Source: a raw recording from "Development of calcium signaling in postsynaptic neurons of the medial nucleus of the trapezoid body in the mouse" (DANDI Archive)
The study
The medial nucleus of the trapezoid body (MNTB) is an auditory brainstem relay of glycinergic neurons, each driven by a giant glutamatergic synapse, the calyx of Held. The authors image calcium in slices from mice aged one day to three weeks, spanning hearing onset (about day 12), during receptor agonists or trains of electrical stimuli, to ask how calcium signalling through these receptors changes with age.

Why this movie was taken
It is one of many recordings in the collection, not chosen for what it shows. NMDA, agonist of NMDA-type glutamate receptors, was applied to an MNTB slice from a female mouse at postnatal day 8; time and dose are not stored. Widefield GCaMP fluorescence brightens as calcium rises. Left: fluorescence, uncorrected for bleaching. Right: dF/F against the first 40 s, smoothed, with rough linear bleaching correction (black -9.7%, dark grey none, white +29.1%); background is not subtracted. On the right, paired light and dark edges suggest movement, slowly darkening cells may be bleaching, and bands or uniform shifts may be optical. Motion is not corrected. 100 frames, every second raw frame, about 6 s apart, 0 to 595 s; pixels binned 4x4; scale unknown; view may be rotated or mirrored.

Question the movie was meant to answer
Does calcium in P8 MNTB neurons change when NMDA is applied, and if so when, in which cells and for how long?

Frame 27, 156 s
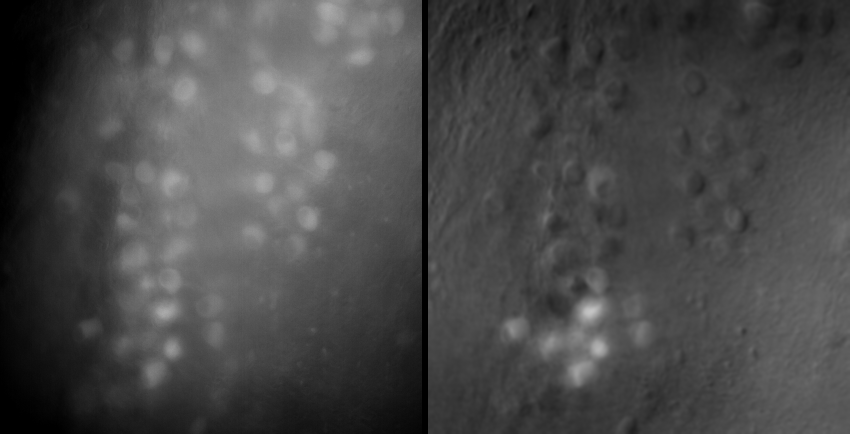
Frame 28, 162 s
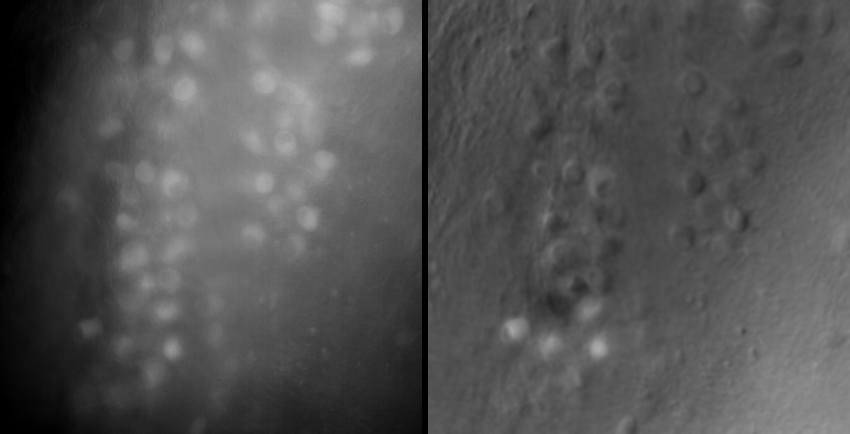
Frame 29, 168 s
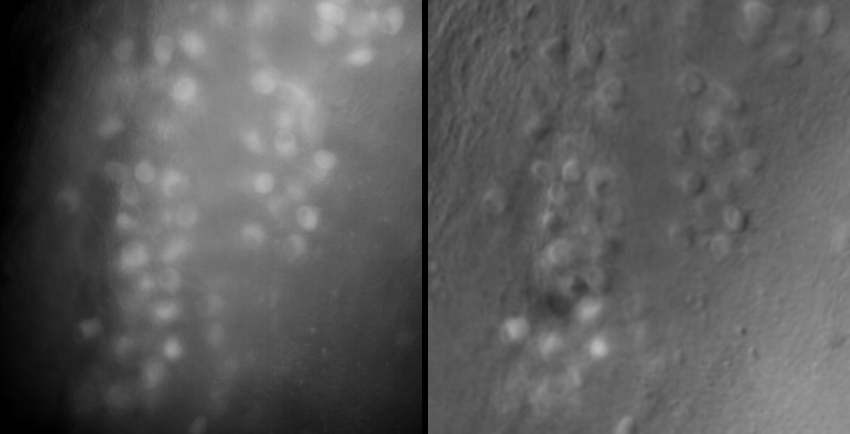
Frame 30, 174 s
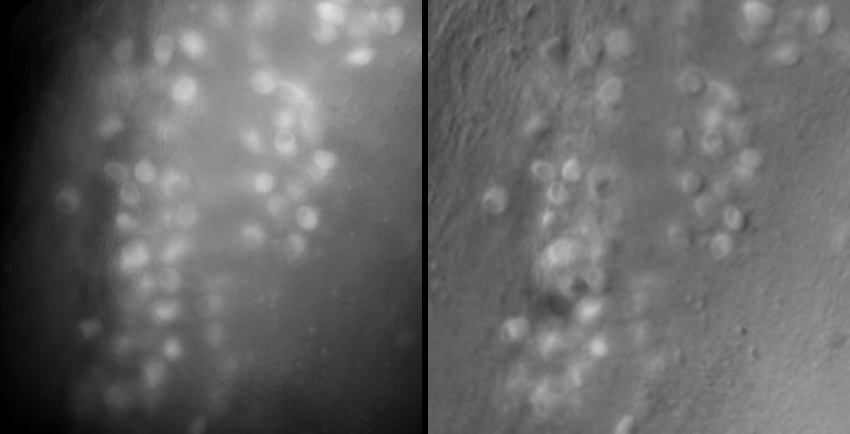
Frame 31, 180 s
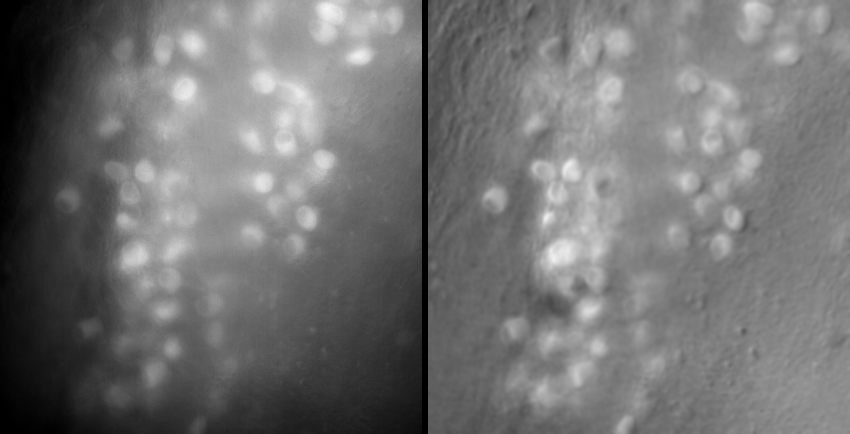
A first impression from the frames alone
A patch of about eight neighbours loads together and mostly clears within 6 s, just before the population rise. Seen: almost quiet at 150 s, bright at 156 s, mostly dim at 162 s, with three cells staying high, then the nucleus-wide rise from 168 s. Most cells in this patch then load again. Known: bath agonist would usually give a spreading, sustained response, whereas a burst of spikes gives a fast rise and fall. Inference: this could be a burst in shared cochlear nucleus axons or coupled cells set off by the first NMDA, or spontaneous synchronous activity. Rapid spatially confined synchrony is not expected if each neuron has its own calyx and responds independently.

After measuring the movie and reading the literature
Brief calcium flash in one patch of neighbouring neurons
In one mouse brain slice exposed to NMDA, seven of 63 measured cells, all in one patch, brightened within the same 6-second gap and most dimmed again before the rest of the nucleus responded; the cause is untested and the flash did not repeat in five other recordings.

What could not be tested comes first. The skipped 3 s frames are not in the movie, the application time is not stored, and no vehicle, tetrodotoxin, AMPA receptor block or coupling-block recording of this event exists. The cause is therefore open, and the precise event was seen once, in 0 of 5 other movies.

What is seen is solid. Between 150 and 156 s, 7 of 63 measured cells in a P8 MNTB slice brighten, with one more borderline; the rest are flat. The jumps are 2-13% above local surround against 0.2% noise, and survive without surround subtraction. All lie in one patch at the lower end of the left column, tighter than any of 20,000 random sets, and still clustered when only left-side cells are compared. Four of 11 detected cells inside the patch's box stay silent. By 162 s five of the seven have lost about 60-100% of the jump; one stays high and the isolated soma, already rising at 150 s, continues. The third 'persistent' cell had been active since about 110 s and is unrelated. Movement (0.1 px), flicker and saturation do not explain it. Light scatter may inflate the smallest jumps.

In the same frame the diffuse tissue on the right flank rises about 5% and keeps climbing, while the mid-nucleus barely changes. This suggests that NMDA was just arriving, and makes a chance spontaneous event less likely. But the support is uneven: the flank leads only weakly in rec_16244129, and not in rec_16244105 or the AMPA movie.

In rec_16244105 (NMDA, P7), 10 of 58 cells step together about 36 s before the steep rise. Those cells are scattered (p = 0.26) and none falls in the next frame. An early-responding subset thus occurs in two slices; clustering and rapid clearing occur in one.

The simplest account is that a few first-reached or excitable cells fired, then accommodated or were shunted by the glycine in the NMDA stock. A burst in shared excitatory fibres would better explain the cluster, and non-calyceal excitation of MNTB is known, but silent cells inside the patch count against it, as does the inhibitory effect of NMDA on evoked release at the immature rat calyx. With frames 6 s apart, 'synchronous' means only 'within the same gap', and clearing within 6 s is ordinary for GCaMP6f. The first reader's argument that such synchrony is unexpected for independent neurons is too strong.

The nearest paper opened is the source itself, which averages 8-12 cells per slice; no passage I read describes the event.

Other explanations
1. Spontaneous synchronous event coinciding with drug arrival (about 22%). For: single cells in this slice show earlier transients (0 s, about 54-150 s, about 108 s onward). Against: those are single cells, mostly lasting tens of seconds; no other multi-cell pulse in this movie, rec_16244129 or rec_16244130. No vehicle recording was listed.
2. Gap-junction or glial coupling (about 8%). For: neighbouring cells. Against: silent cells within the patch, unequal persistence. One search found no report of coupling in MNTB, which is weak evidence. Untested.
3. Artefact: movement, focus, flicker, saturation, solution optics, or scattered light (about 5%). For: row band in frame 27, flank change in the same frame; widefield halo may inflate the smaller jumps, e.g. (147,338). Against: 0.1 px shift, discrete soma and ring footprints, silent neighbours, no pre-drug pulse in other flicker frames, no saturation.
4. The flank rise may be an optical effect of solution change and not calcium. Untested; it would remove part of the support for NMDA having acted by 156 s, though a solution change would still mark arrival.

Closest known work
Nearest opened: PMC13679670 (source). Same preparation and NMDA response; it averages cells and no passage read mentions an early cluster. It cites Wang et al. 2023 (same laboratory; not opened, not found by search): a group I mGluR agonist triggers patterned, spike-dependent synaptic activity in MNTB, a different receptor and single-cell recording.
- PMC13197447 (opened, passages): excitatory non-calyceal inputs to MNTB, possibly calyx collaterals; a possible shared route, but no imaging of clusters.
- PMC5541344 (opened, passages): NMDA receptors in P7-9 rat calyces; activation reduces calcium current and evoked release, which counts against extra release.
- PMC7689866 (opened, passages uninformative; abstract): developing cells contacted by several calyces, functionally sporadic.
- PMC8871368 (abstract only): cochlea-driven bursts in prehearing MNTB, absent mechanism in a slice.
What is left as new: one brief, clustered event in 7 of 63 cells before the NMDA response, in one slice.

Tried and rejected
- Motion or focus jump: about 0.1 px, too small. Row flicker: other flicker frames give no pre-drug pulse. Saturation: none.
- Surround subtraction as the source of the jumps: rejected, they survive without it.
- Excerpting and averaging: the movie shows every second raw frame, binned 4x4. Binning and display cannot create a jump in 7 cells alone. Skipping frames does affect timing: cells firing up to almost 6 s apart would look simultaneous, so synchrony is unproven and the true duration unknown.
- The right panel (bleach-corrected, smoothed dF/F) was not used for the counts.
- Row-deflickered detector: reduced even the main event to 2 blobs, so its whole-run negatives are limited; the plain local-contrast detectors also found no multi-cell pulse in rec_16244129 and rec_16244130.
- In rec_16244090 a check gives up to 7-10 'pulses' per frame at frames 55-58, during the steep rise with about 257 raw units per grey level; I treat these as steep-rise and quantisation effects, but an event there is not excluded.
- Early claim that flank tissue leads in all young NMDA slices: withdrawn; clear here, weak in rec_16244129, absent in rec_16244105.
- rec_16244085 (P21) shows no population response in its mean trace and cannot test timing.

